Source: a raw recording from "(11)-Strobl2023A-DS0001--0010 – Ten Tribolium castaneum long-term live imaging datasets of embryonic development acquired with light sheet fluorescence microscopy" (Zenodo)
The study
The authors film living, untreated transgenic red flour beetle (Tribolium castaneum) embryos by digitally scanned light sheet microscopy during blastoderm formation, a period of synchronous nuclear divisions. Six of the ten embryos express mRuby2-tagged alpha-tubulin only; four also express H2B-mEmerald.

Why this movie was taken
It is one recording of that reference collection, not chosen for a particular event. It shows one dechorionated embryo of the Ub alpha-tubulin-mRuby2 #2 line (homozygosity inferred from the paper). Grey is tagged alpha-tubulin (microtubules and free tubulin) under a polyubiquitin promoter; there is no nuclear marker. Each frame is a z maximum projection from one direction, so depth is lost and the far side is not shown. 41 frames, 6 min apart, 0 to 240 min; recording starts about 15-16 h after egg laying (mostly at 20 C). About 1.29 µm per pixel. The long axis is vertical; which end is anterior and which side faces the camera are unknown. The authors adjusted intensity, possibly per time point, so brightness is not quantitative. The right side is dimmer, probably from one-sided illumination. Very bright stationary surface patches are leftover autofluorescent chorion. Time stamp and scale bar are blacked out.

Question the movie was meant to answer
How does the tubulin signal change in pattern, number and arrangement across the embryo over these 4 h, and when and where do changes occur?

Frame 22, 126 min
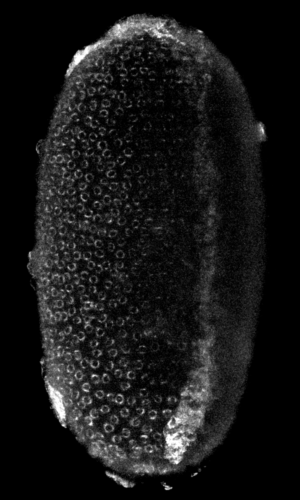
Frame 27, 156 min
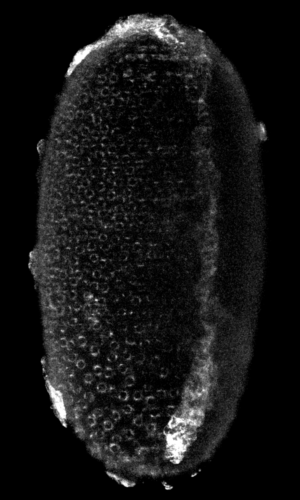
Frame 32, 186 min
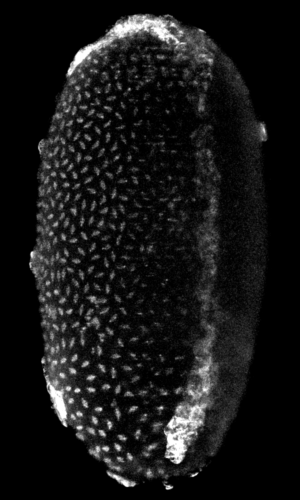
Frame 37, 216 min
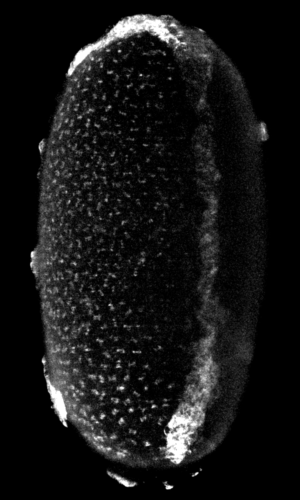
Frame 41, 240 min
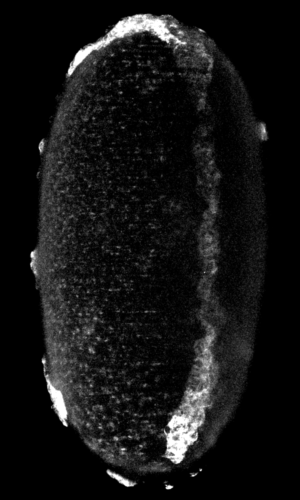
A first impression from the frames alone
Midzone bars outlast the third division with no clear daughter rings. Seen: short bright bars with flared ends, often H-shaped, persist from about 204 to 222 min and become puncta by 228 min. After both earlier divisions the bridges vanished within about 12 min and clear rings appeared. Inference: they may be midbodies stabilised by ingrowing membrane, which would be an early tubulin sign of cellularisation, or central spindles in a slow mitotic exit. Another embryo of the line was reported in the summary to show similar bars, so this is unlikely to be a single-embryo accident.

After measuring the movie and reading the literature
Spindle remnants linger after the twelfth division wave
In two of four beetle embryos, the bright microtubule spot between separating nuclei clearly lasted longer after the third filmed division wave than after the second, and in the embryo studied here the tubulin rings that normally follow were not seen; why is untested.

Between separating nuclei runs a bundle of microtubules, the central spindle. In this Tribolium embryo it is brief in the first two filmed waves: dumbbells become tubulin rings, one around each daughter, by frames 8 and 20. After the third wave, the twelfth in the paper's numbering, short flared bars remain through frames 35-38, fade into puncta, and no clear rings return by frame 41.

What this means cannot be tested here, because there is no membrane or nuclear marker. The timing difference can be. In the lower third, 22 of 39 tracked spindles kept an unbroken bright midzone to +24 min after wave 3, against 4 of 35 after wave 2; in the upper region 57 of 98 against 8 of 70; at random positions 4 of 78. These are individual tracks, so averaging did not create them. The waves are matched within a frame, and starting wave 3 a frame late leaves 32 of 51 and 37 of 99. Within-frame ranks, which resist display adjustment, agree. The template test is less kind: by +24 min, bar shape itself is not clearly above random positions, so a bright compact midzone is the secure statement.

Repeating it narrowed the claim. DS0001 agrees clearly (33 of 69 against 7 of 37). DS0005 agrees weakly once aligned (15 of 72 against 3 of 66). DS0003 does not establish it: its lower region is crossed by a slow mitotic wave that mimics persistence, and its aligned top region shows no gain at +18 min. I therefore claim two of four embryos.

Ring absence is supported only in DS0004, where shrunken, noise-matched interphase images still yield 12-31 rings but real frames 36-41 yield 0-2. In the other three the control fails or nearly fails. Projection could hide daughters that sink deeper, and crowding could merge their arrays.

I favour central spindles held or compacted as cells close, at about 45%. Against it, no narrowing is resolved, the signal widens and fades within roughly 30-50 min, and DS0003 does not follow. Slow mitotic exit is a serious rival.

The nearest paper opened is the source, PMC10602009; its retrieved passages describe wave 10 and do not report this. Midzones becoming midbodies is known generally (abstract). Van der Zee 2015 on Tribolium cellularisation was not open, so earlier description is possible. Membrane, H2B and tubulin filmed together every minute would decide: furrows beside the bars from the start favour midbodies; delayed nuclei without furrows favour slow exit.

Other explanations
1. Slow mitotic exit with delayed nuclear reformation and no membrane role: about 30%. For: gradual decay, no rings. Against: the spindle stage looks equally long in waves 2 and 3 of DS0004 (about frames 15-17 and 31-33), but 6 min sampling is coarse and no nuclear marker exists.
2. Crowding, resolution or projection: smaller, closer daughters whose abutting arrays merge into one bright centre, or that move deeper: about 20%. For: spindles are shorter (9.3 to 7.5 px lower, 9.0 to 6.1 px upper), and ring controls fail in the other embryos. Against: the DS0004 ring control works.
3. Analysis or display artefact: under 5% for DS0004. Random tracks, earlier waves, individual-track counts and within-frame ranks argue against it. It did produce an apparent repeat in DS0003, through a travelling mitotic wave.

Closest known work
Nearest opened: PMC10602009 (keyword passages). Same line; describes mitotic phases of wave 10. Left as new: the wave-3 against wave-2 midzone difference, in 2 of 4 embryos, and ring absence in one.
PMC6794076 (keyword passages): Tribolium Fog signalling affects blastoderm cellularisation; no tubulin midzones seen there.
PMC6047830 (keyword passages): Tribolium morphogenesis; cites van der Zee 2015; no midzones seen.
PMC13313101 (keyword passages): progressive ant cellularisation using LifeAct, not tubulin.
PMC4365978 (abstract only): ring constriction compacts midzones into midbodies; general animal cells.
Not read: van der Zee 2015 on Tribolium cellularisation, the most relevant (searched); Benton 2013, PMC3930475 (not open). They may already describe related events.

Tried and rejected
First tracker lost spindles at the telophase displacement and was replaced. Plain ring template could not separate small rings from blobs; a centre dip and shrunken controls were added.
Withdrawn from my first report: '4 of 4 embryos'. DS0003's lower-region result was caused largely by averaging a travelling mitotic wave, and DS0005 had been started one frame before its peak.
Bar-shape matching did not separate clearly from random positions by +24 min.
Z-scores can be inflated when daughter arrays are weak, so counts, contrast and rank are given too. Axis anisotropy gave NaN values and blob counts were threshold-dependent; neither is used.

